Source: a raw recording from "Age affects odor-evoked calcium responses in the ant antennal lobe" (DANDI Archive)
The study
The authors image calcium in the antennal lobe of living clonal raider ants (Ooceraea biroi) during odour stimulation, to ask whether odour coding differs between young, nurse-like ants (about two weeks old) and older, forager-like ants (about two months old). Ants receive general odorants, alarm pheromones or paraffin oil solvent.

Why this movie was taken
It is one of many recordings across ages, odours and concentrations, not chosen for what it shows. This 61-day-old worker was given 48% ethylpyrazine, a general odorant, triggered from 2.4 to 7.4 s. GCaMP6s is in Orco-positive olfactory sensory axons in the glomeruli (brighter when calcium rises). Right antennal lobe, two-photon; up is lateral, right is anterior. Top row: mean of 4 planes 25-70 µm deep; bottom row: mean of 4 planes 85-130 µm deep. Left: fluorescence; right: dF/F against the first 3 volumes (dark grey none, brighter a rise, black a fall). 40 volumes, 1.21 s apart, 0 to 47.18 s; 0.385 µm per pixel. Only 8 of 33 planes are used, so glomeruli outside them are missed. Aligned in x and y only: depth shifts can give flicker or mottling, and bleaching slow dimming. Rows have separate intensity contrast.

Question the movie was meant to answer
Does calcium in the antennal lobe change around the ethylpyrazine stimulus in this older ant, and if so where, when and for how long?

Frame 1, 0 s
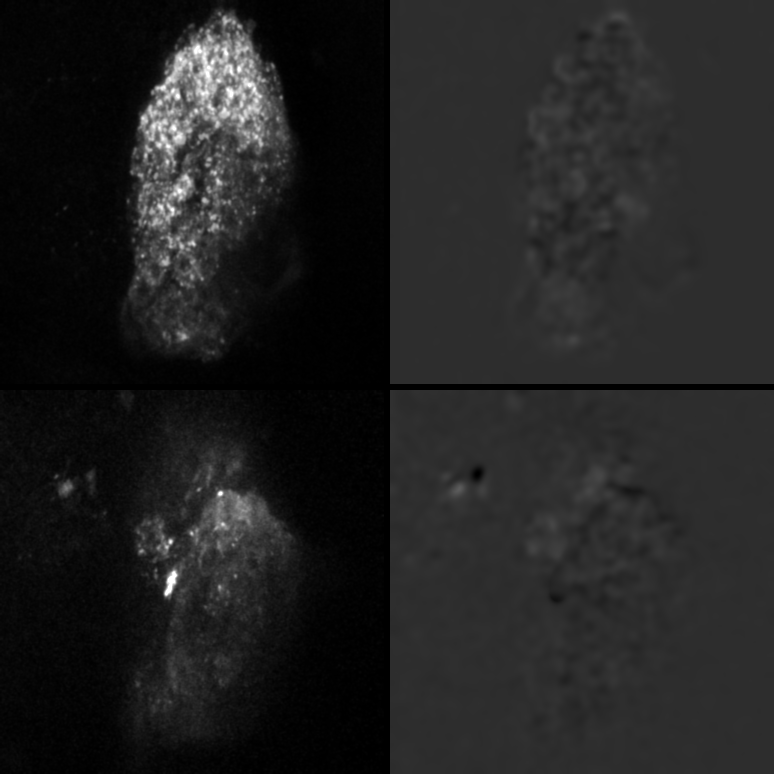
The olfactory sensory neurons of this older ant are at their pre-odour baseline, with no odour-driven glomerulus yet standing out. Their cell bodies lie in the antenna, and each sends an axon to the antennal lobe, where axons of like-tuned neurons converge in glomeruli; other work counts about 500 in this species. Normally an odorant opens a receptor-Orco channel, the neuron fires, and calcium enters its terminals and drives transmitter release onto projection neurons and local interneurons. GCaMP6s reports that presynaptic calcium, so the recording shows the input to the lobe rather than its output.

The terminals densely fill the shallow neuropil as fine bright grains, strongest laterally and posteriorly, while the deep planes hold a dimmer mass with a small separate cluster on its posterior side. This resting brightness mixes indicator level, terminal density and resting calcium, so it does not rank activity. dF/F is near zero, with weak mottling. The faint rise in the posterior cluster falls within the baseline volumes, and the adjoining fall and rise posterior to the lobe suggest slight tissue movement.

Ethylpyrazine, starting at 2.4 s, will test which glomeruli receive input. If coding is sparse, only a few should brighten, probably within one or two volumes.

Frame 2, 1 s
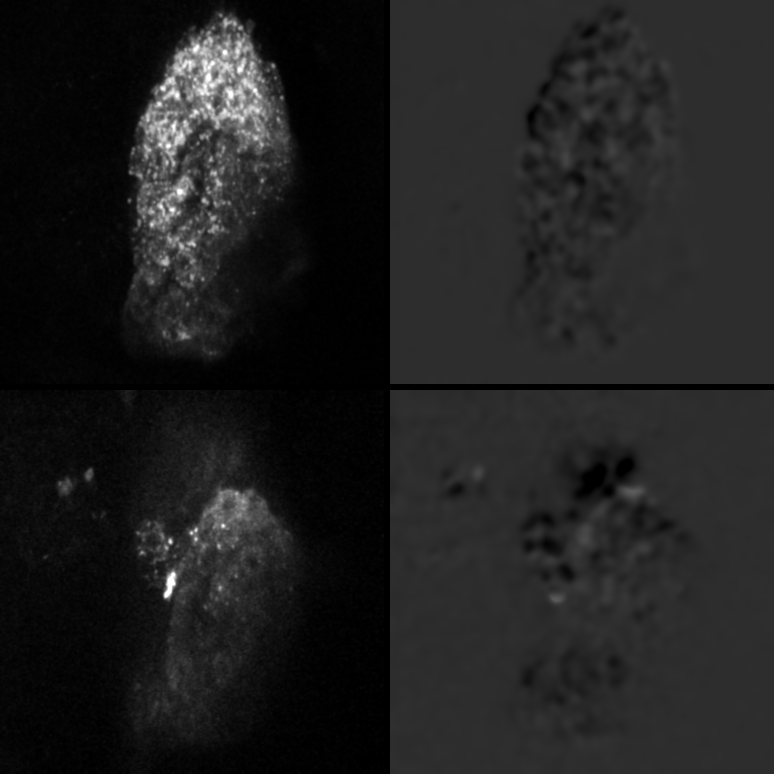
The sensory axons are still in their pre-odour state, and the brain itself has probably moved in depth, so I see no convincing calcium response yet. In the deep planes, the strands along the lateral border of the lobe have faded from the fluorescence image and dF/F falls sharply there. A narrow rise lies right beside the fall, where the lobe's lateral edge now looks crisper. The posterior cluster has also swung from a faint rise to patchy falls, which suggests its earlier rise was movement too.

Reduced firing could lower terminal calcium, but GCaMP6s usually dims over a second or more, and paired falls and rises along edges fit structures leaving and entering the imaged planes better. Muscle contraction or haemolymph pumping in the living ant could shift the brain this way, though neither is visible here. The shallow terminals keep their arrangement, with only fine mottling, so no glomerulus stands out before ethylpyrazine. Later changes at these deep borders will need caution.

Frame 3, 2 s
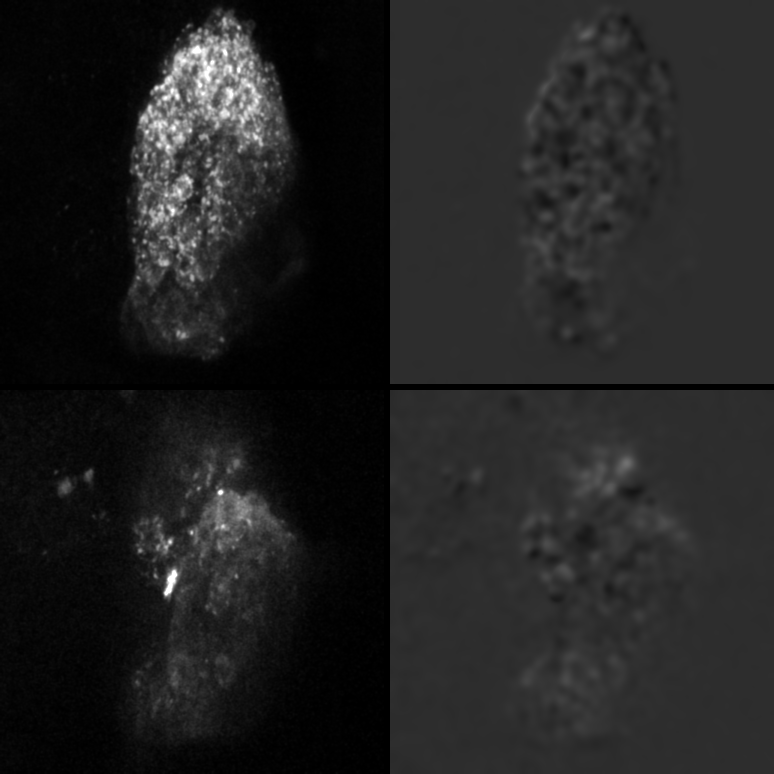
The brain has probably settled back towards its earlier depth, and the sensory terminals still show no clear odour response. In the deep planes, the strands on the lateral border have reappeared in the fluorescence image and swing from a fall to a rise in dF/F, while the edge beside them does the opposite. The posterior cluster and the medial neuropil also turn from falls to faint, patchy rises, with ring-like outlines medially that may be glomerular rims returning to focus. So many structures reversing together, some in opposite directions, supports the earlier movement reading over spiking in particular axons.

This volume falls at about the 2.4 s trigger, so ethylpyrazine has probably had little or no time to reach the antenna and drive calcium into the terminals. It also belongs to the three-volume baseline, so a fall at 1 s necessarily leaves a compensating rise in the others. The shallow terminals show only fine mottling.

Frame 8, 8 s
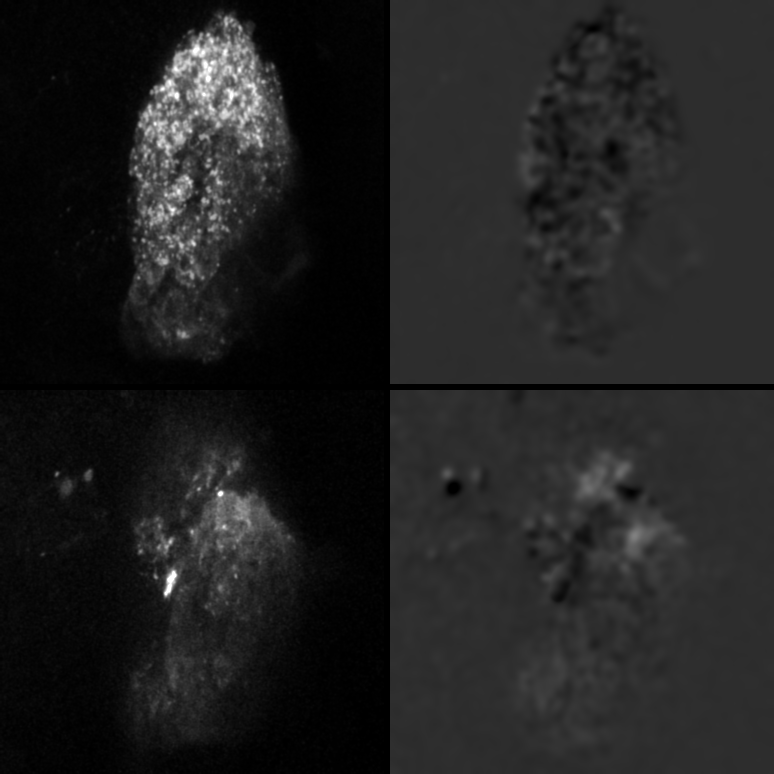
Ethylpyrazine has produced no clear calcium rise during most of its 2.4 to 7.4 s window, but a candidate response now appears just after it ends. In the anterior part of the deep neuropil, a compact patch of sensory terminals brightens in dF/F at 8 s, where there was only a faint, diffuse rise before. One or a few glomeruli receiving input could look like this.

The brain is still moving, though. The lateral strands rose most at 4 s, vanished at 7 s and are back now, each rise paired with a fall at the adjoining edge, and the medial haze at 4 s rose with them. Yet the anterior patch was not focal at 4 s, when the strands were brightest, so that same shift does not easily explain it. Late odour arrival, an off-response or a different tilt remain possible. Persistence and smooth decay would favour calcium. The shallow terminals show mottled, mostly slight falls, probably movement plus some bleaching, with no glomerulus-shaped rise.

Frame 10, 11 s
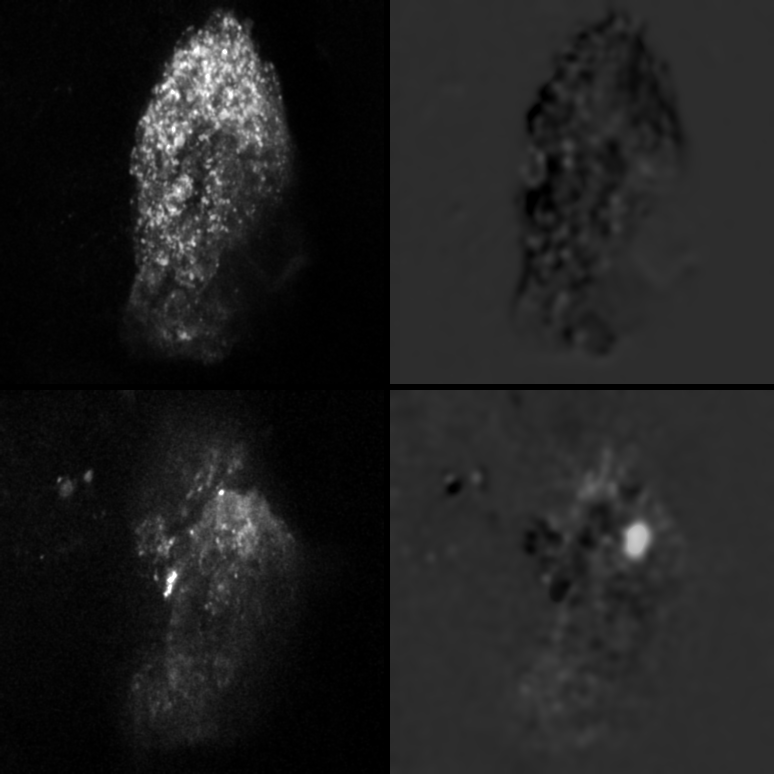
The sensory axons of one glomerulus, or a tight pair, are now showing a convincing calcium rise in the anterior deep neuropil. The broad patch from 8 s gains a bright core at 10 s, and by 11 s it is a strong, sharply bounded oval whose fluorescence has more than doubled over baseline. Its surrounding halo fades as the core climbs, so the halo was probably movement or out-of-focus haze. The lateral strands' rise also weakens and no matching fall appears beside the oval, so a depth shift explains it poorly.

Like-tuned axons converging on one glomerulus would confine calcium this way. The rise is still building over 3 s after the trigger ended, probably because ethylpyrazine reached or cleared the antenna late and GCaMP6s reports sustained firing slowly; an off-response remains possible.

The shallow terminals show mostly falls, deepest along the lobe's borders, which fits movement plus bleaching. In these planes, input looks very sparse.

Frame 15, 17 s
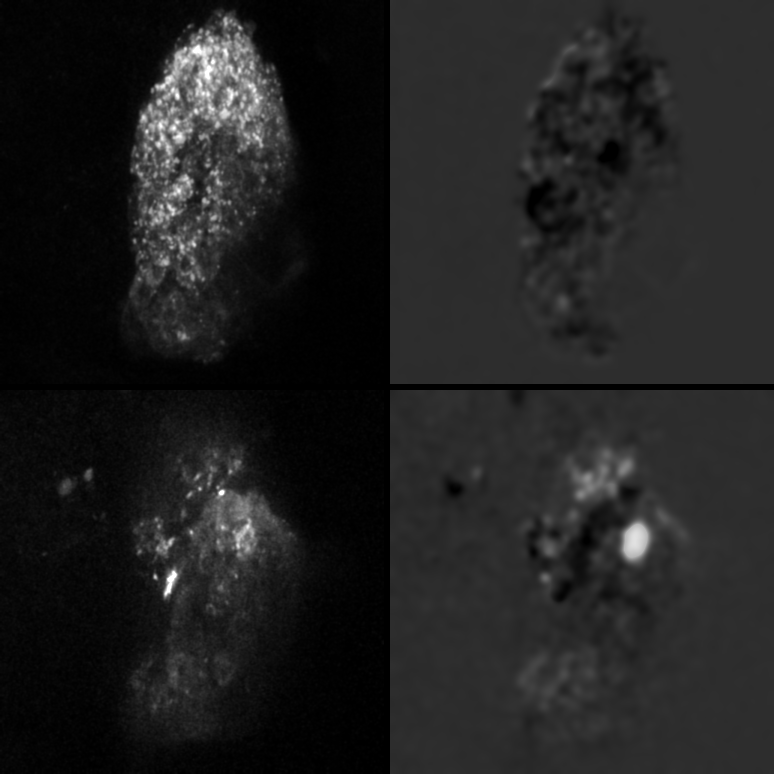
The sensory axons of the responding glomerulus have taken in much more calcium since 11 s and are now holding it, almost 10 s after the ethylpyrazine trigger ended. The oval keeps its place and outline, but its rise over baseline grows by about half, from roughly 120% at 11 s to 185% by 13 s, then stays level to 17 s. Meanwhile the lateral strands drop to a fall at 12 s and climb to a patchy rise by 15 to 17 s, so a response that climbs and then holds through that shift strengthens the calcium reading.

GCaMP6s usually decays over a second or a few, so calcium is probably still entering these terminals. Lingering odour at this high concentration or prolonged firing after odour removal could sustain it; a long off-response is not excluded.

No second glomerulus joins convincingly. The line along the anterior border and the medial haze resemble edges returning to focus. In the shallow planes, two compact falls deepen; suppressed spontaneous firing is possible, but both had begun before the oval brightened, so bleaching or depth drift is likelier.

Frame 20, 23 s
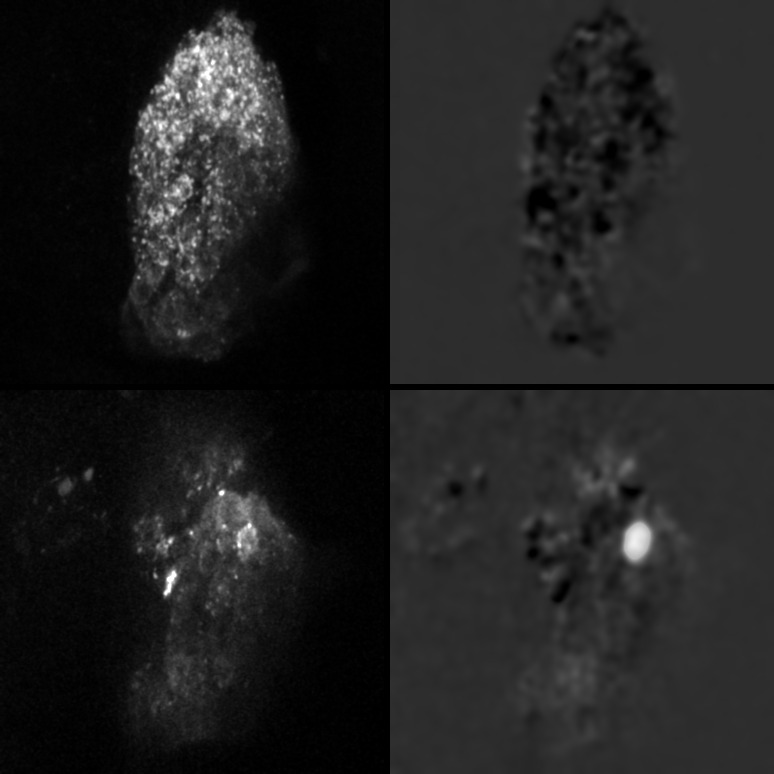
The sensory axons of the responding glomerulus have gained still more calcium and peak at about 22 s, some 14 s after the ethylpyrazine trigger ended. The oval keeps its place while its rise over baseline grows from about 185% at 17 s to nearly 220% at 22 s, and it is almost as high at 23 s. Meanwhile the lateral strands climb to a peak at 22 s and drop within one volume, yet the oval barely changes across that drop, so this back-and-forth tissue movement hardly touches it.

So long a response outlasts GCaMP6s's own decay, so these terminals probably keep receiving spikes, perhaps because ethylpyrazine lingers in the air line or on the antenna, or because these neurons adapt little. The further climb shows that the indicator was not at its ceiling on the 13 to 17 s plateau. A slow, lasting depth drift is less likely but cannot be excluded until the signal falls.

No second glomerulus joins. The shallow falls become more widespread and speckled without glomerular borders, which fits drift and bleaching better than inhibited firing.

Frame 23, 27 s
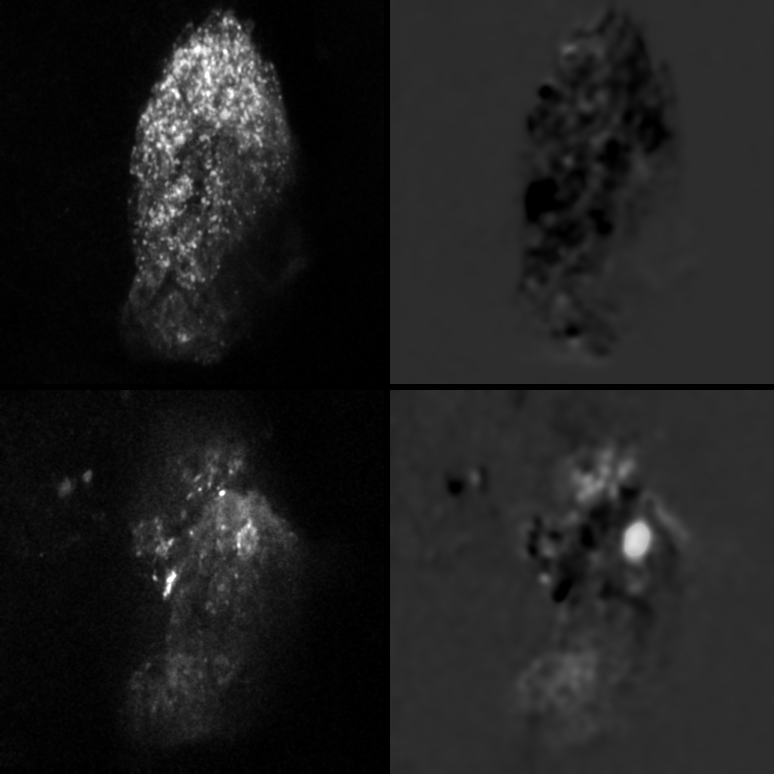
The sensory axons of the responding glomerulus still carry high calcium nearly 20 s after the ethylpyrazine trigger ended, but the response has probably passed its peak. The oval keeps its place and dims in each volume from 23 to 27 s, its rise over baseline easing from about 216% to 180%. If that is real, calcium clearance is beginning to outpace entry, as expected if lingering odour is thinning out or the neurons are adapting. The loss is about a sixth and the tissue shifts at the same time, so movement may contribute part of it.

The brain has probably moved in depth again. The lateral strands rise by 24 to 25 s and stay up, a thin line sharpens along the anterior border with a fall beside it, and the medial haze stays up with them. The far-medial rise is diffuse, so I do not count it as a second input. The shallow terminals mostly show deeper, patchy falls, still without a glomerulus-shaped rise.

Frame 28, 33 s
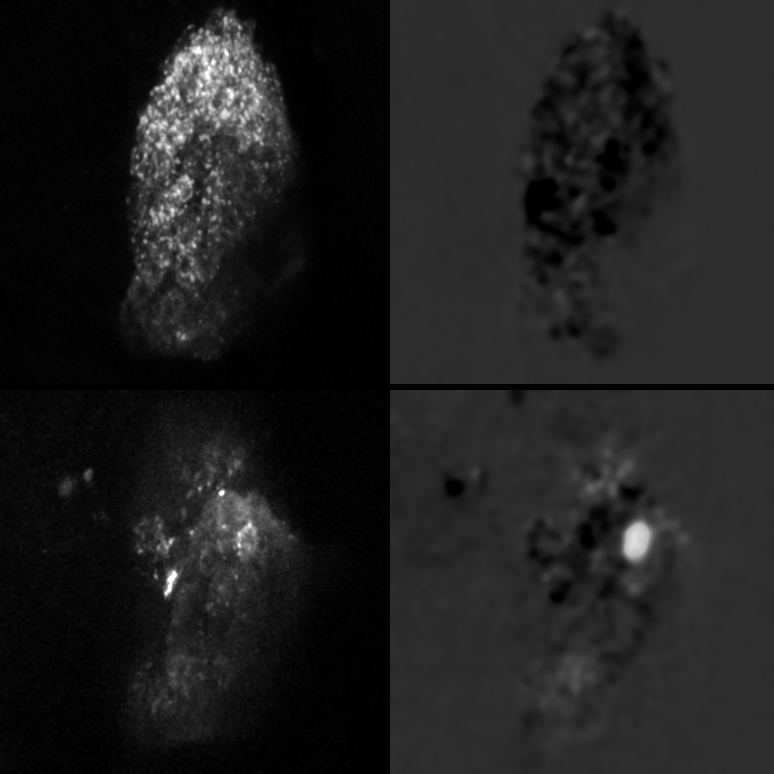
The sensory axons of the responding glomerulus are still holding their calcium high about 25 s after the ethylpyrazine trigger ended, but on a lower level than at the 22 s peak. The oval wavers between 27 and 33 s and ends at about 172% over baseline, close to its 27 s value and a fifth below its highest. Calcium entry therefore seems to have eased and then roughly matched clearance again, most simply because thinning odour still keeps these neurons firing.

The brain meanwhile rocks in depth. The lateral strands, the line along the anterior border and the medial haze weaken, recover and weaken again, peak together at 31 s and fade by 33 s. This shared rhythm supports movement rather than new input. A small, weak rise of roughly 30% lies about 18 µm medial to the oval and does not follow the strands' rhythm, being present whether they are strong or weak. It could be a weakly driven second glomerulus, but it is too faint to be sure. The shallow terminals keep their patchy falls, deepest at the posterior border, and still show no response.

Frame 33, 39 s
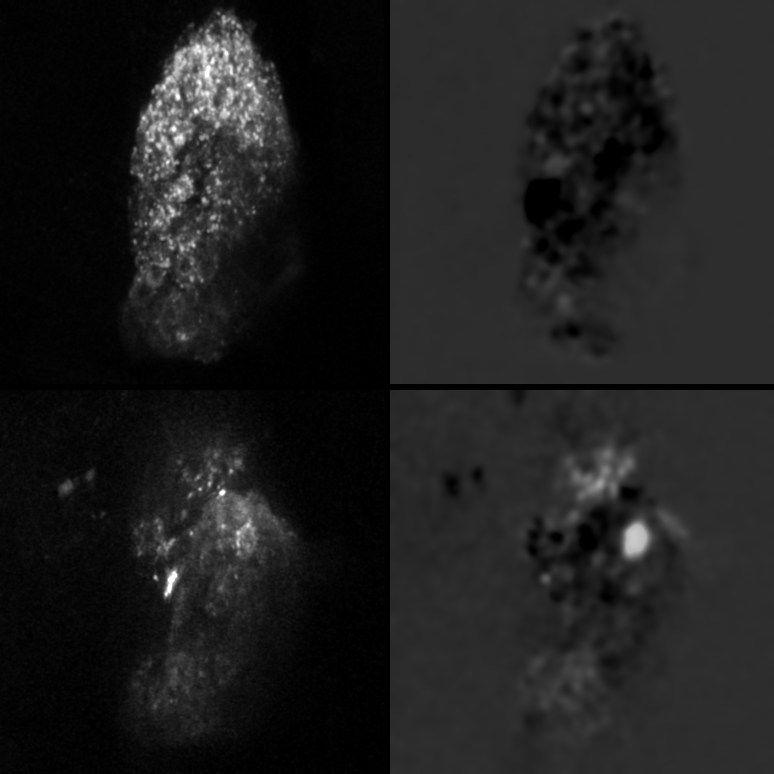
The sensory axons of the responding glomerulus still carry clearly raised calcium almost 32 s after the ethylpyrazine trigger ended, but a decline is now under way. The oval's rise over baseline falls from about 180% at 34 s to 128% at 39 s, some 40% below its peak, and its outline shrinks. The easing shows at 35 to 38 s when the lateral strands are weak, and continues as they strengthen, so rocking in depth explains it poorly. The rest of the deep neuropil has lost only a few per cent, so bleaching is far too small to account for it. Calcium clearance now outpaces entry, probably as lingering odour thins out or the neurons adapt.

The lateral strands and the line along the anterior border rise together at 35 s, fade by 36 s and jump again at 39 s, which again marks movement. The weak rise medial to the oval fades by 38 to 39 s even as the strands brighten, which leaves open a weak, brief second input. The shallow terminals keep their patchy falls, with no response.

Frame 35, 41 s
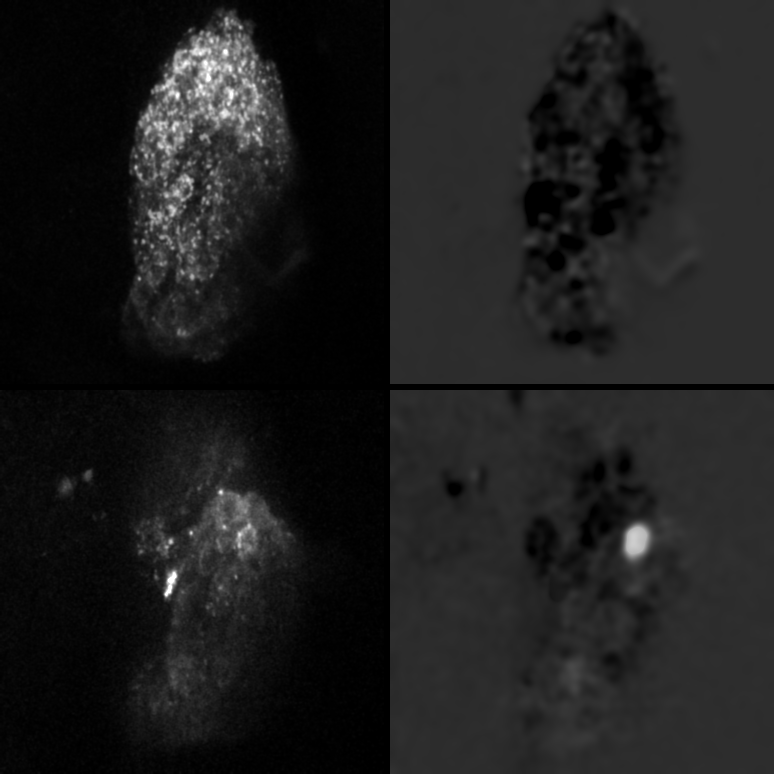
The sensory axons of the responding glomerulus keep a reduced but strong calcium signal about 34 s after the ethylpyrazine trigger ended, even as the brain makes one of its larger depth shifts. The oval is about as bright at 41 s as at 39 s, near 130 to 135% over baseline, with only its outline slightly rounder, so the decline has paused well below the 22 s peak. Entry again roughly balances clearance in these terminals at this lower level, perhaps because a residue of odour still drives them.

The lateral strands weaken a little at 40 s, then vanish from the fluorescence image by 41 s, turning from a rise to falls. The line along the anterior border disappears and the medial haze fades with them. In the shallow planes, falls deepen while a faint bent line appears outside the lobe on its anterior-medial side, so tissue at both depths shifted together. The oval's survival through this argues that its brightness reflects calcium, though a slow drift is not fully excluded. No further glomerulus joins.

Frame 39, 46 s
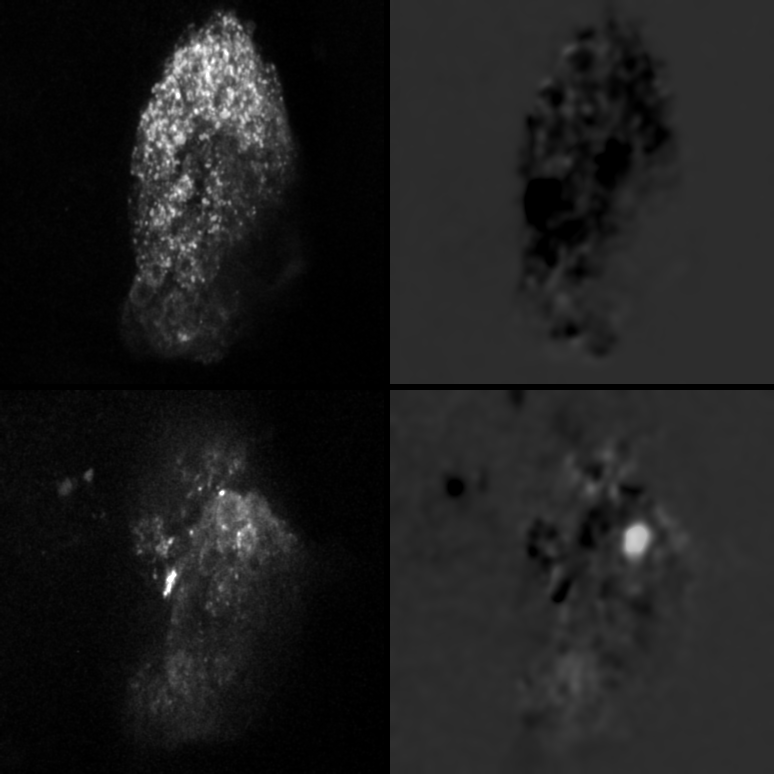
The sensory axons of the one clearly responding glomerulus still hold raised calcium at 46 s, almost 39 s after the ethylpyrazine trigger ended. With the recording nearly over, their return to baseline has not been seen. The oval keeps its place and stays between about 120 and 130% over baseline from 42 to 46 s, some 40% below its peak, so the fall before 39 s has given way to a lower, steady level. Lingering odour or continued firing probably maintains calcium entry at this reduced rate.

The brain keeps rocking around it. The lateral strands return at 42 s, weaken, fall at 45 s and return at 46 s, and the anterior border line changes too. A fall seen repeatedly earlier returns sharply at 46 s along the very bright rod on the lobe's posterior-lateral border, with a faint rise beside it, so I read it as displacement rather than inhibition. The shallow falls flicker similarly, and no second glomerulus joins in these planes.

